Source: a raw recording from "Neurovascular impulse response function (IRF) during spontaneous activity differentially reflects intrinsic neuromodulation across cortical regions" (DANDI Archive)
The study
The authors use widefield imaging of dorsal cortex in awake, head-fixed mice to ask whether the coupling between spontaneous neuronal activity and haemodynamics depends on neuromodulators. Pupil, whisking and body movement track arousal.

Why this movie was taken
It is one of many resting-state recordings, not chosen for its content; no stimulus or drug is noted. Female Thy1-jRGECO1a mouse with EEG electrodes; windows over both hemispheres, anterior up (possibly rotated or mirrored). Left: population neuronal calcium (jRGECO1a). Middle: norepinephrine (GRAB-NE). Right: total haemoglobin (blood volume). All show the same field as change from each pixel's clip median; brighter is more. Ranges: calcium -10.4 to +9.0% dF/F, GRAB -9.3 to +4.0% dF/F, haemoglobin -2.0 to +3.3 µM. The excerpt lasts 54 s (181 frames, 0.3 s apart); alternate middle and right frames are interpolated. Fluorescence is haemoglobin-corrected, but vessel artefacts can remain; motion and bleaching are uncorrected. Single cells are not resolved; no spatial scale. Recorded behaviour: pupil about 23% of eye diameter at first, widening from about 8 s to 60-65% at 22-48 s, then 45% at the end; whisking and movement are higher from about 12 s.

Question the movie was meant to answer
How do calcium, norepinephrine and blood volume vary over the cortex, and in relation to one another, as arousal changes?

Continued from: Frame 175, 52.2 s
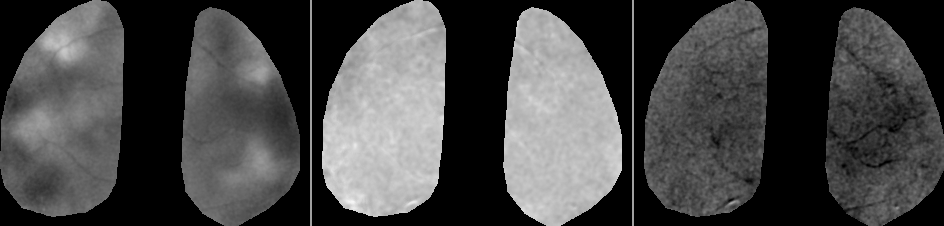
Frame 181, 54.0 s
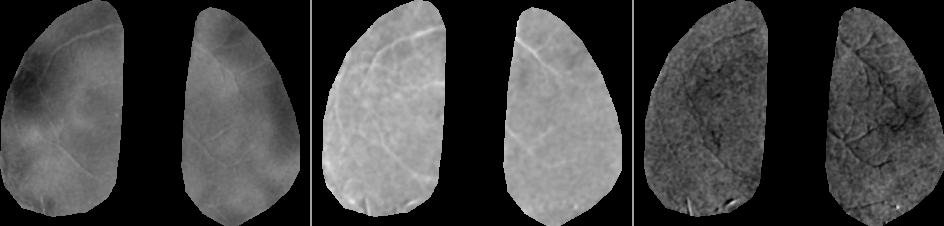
Excitatory neurons keep cycling between lateral bursts and quiet as arousal wanes. The paired lateral foci peak at 52.5 s, strongest posterolaterally in the vessel-rich hemisphere, and largely collapse by 52.8 s. Weak patches then merge into a broader lateral rise on both sides at 53.7 s, which gives way to lateral lows by 54.0 s, probably a partial down state.

Blood volume first brightens frontolaterally in the vessel-rich hemisphere by 52.8 s, within about a second of the anterolateral burst, as brief local neurovascular dilation would predict. At 53.4 s it then rises by 0.5-1 µM nearly everywhere and falls back by 54.0 s. This field-wide swing is too uniform to follow the foci, so a movement, pressure or autonomic change probably adds to local dilation. Little extra appears at the stronger posterolateral focus, so coupling may differ between regions.

GRAB-NE falls by about 2% across both hemispheres between 51.6 and 54.0 s but stays well above its starting level. Tissue dims at 54.0 s even as blood volume falls, opposite to simple absorption error, so slow norepinephrine clearance with the narrowing pupil is plausible. Brightened vessels remain residual artefact.

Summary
Excitatory neurons, noradrenergic axons and arterioles together set cortical blood volume: local firing dilates vessels after a delay, while norepinephrine can constrict them. In low arousal (0-12 s), calcium lay about 4% below median, with large, often bilateral swings between bursts and quiet; GRAB-NE was low and blood volume mostly high, peaking at 5.4 s after a medial surge. Higher blood volume and stronger bilateral correlation are also reported in NREM sleep (PMC7758068), but sleep was not established here. As movement began, calcium rose across the whole cortex (half-way at about 12.9 s), then GRAB-NE (about 14.1 s), which neared a plateau by 15.6 s but dipped at 19.2 s as vessels filled. Medial surges continued to about 22 s, with matching blood volume at 22.8 s. After 24 s calcium settled to smaller, flatter patterns, GRAB-NE stayed high and blood volume fell. Probable arterioles still filled at 38.4-39.0 s. As the pupil narrowed, regional bursts grew somewhat and GRAB-NE fell about 2% in the last few seconds while blood volume remained mostly low.

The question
This movie answers partly. Norepinephrine varies slowly and broadly. Calcium varies quickly and regionally, but also steps up with arousal. Blood volume combines both: locally it follows calcium by about 1.2 s (0.9-1.5 s), with similar correlation (about 0.6-0.7) and gain (about 0.2 µM per % calcium, at lowest 0.16) before and during high norepinephrine. Its overall level is lower when GRAB-NE is high, but the lasting fall came only after 24 s, several seconds after GRAB-NE neared its plateau, once calcium surges subsided. Constriction by norepinephrine, opposed at first by neuronal drive, would explain this but is unproven. The slow GRAB-NE rise of 4-5% is larger than its apparent inverse blood-volume error predicts, and a norepinephrine-blind sensor in another mouse, with smaller pupil changes, varied only between about -1.6 and +2.0%. Fast GRAB-NE dips that mirror blood volume should not be trusted. Sampling (0.3 s calcium, 0.6 s the others), motion, blood pressure and having only one arousal episode also limit the answer.

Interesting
1. Arousal flattens calcium more than it uncouples the hemispheres. Regional differences fall by more than half, yet medial cortex on the two sides stays tightly correlated (above 0.9 early and late), and medial and lateral calcium mostly rise together despite some alternation. Lopsided patches at 31-37 s are an exception. The pattern is clear, the mechanism a guess. Test with EEG, faster imaging, and callosal or thalamic silencing.

2. Probable arterioles fill at 38.4-39.0 s despite high GRAB-NE and low blood volume, and local coupling gain barely changes. Norepinephrine might lower vascular tone's set point for volume without blocking fast dilation. Moderate confidence in the filling, low in the cause. Test with two-photon arteriole diameters, locus coeruleus stimulation or silencing, and local adrenergic blockers.

3. GRAB-NE keeps most of its rise and blood volume is low at 54.0 s, though the pupil has narrowed to 45%. Norepinephrine clearance or vascular recovery may outlast pupil-linked arousal. Low-to-moderate confidence, since absorption error and sensor kinetics compete. Test with longer recordings, locus coeruleus axon calcium and a norepinephrine-insensitive GRAB mutant in the same protocol.

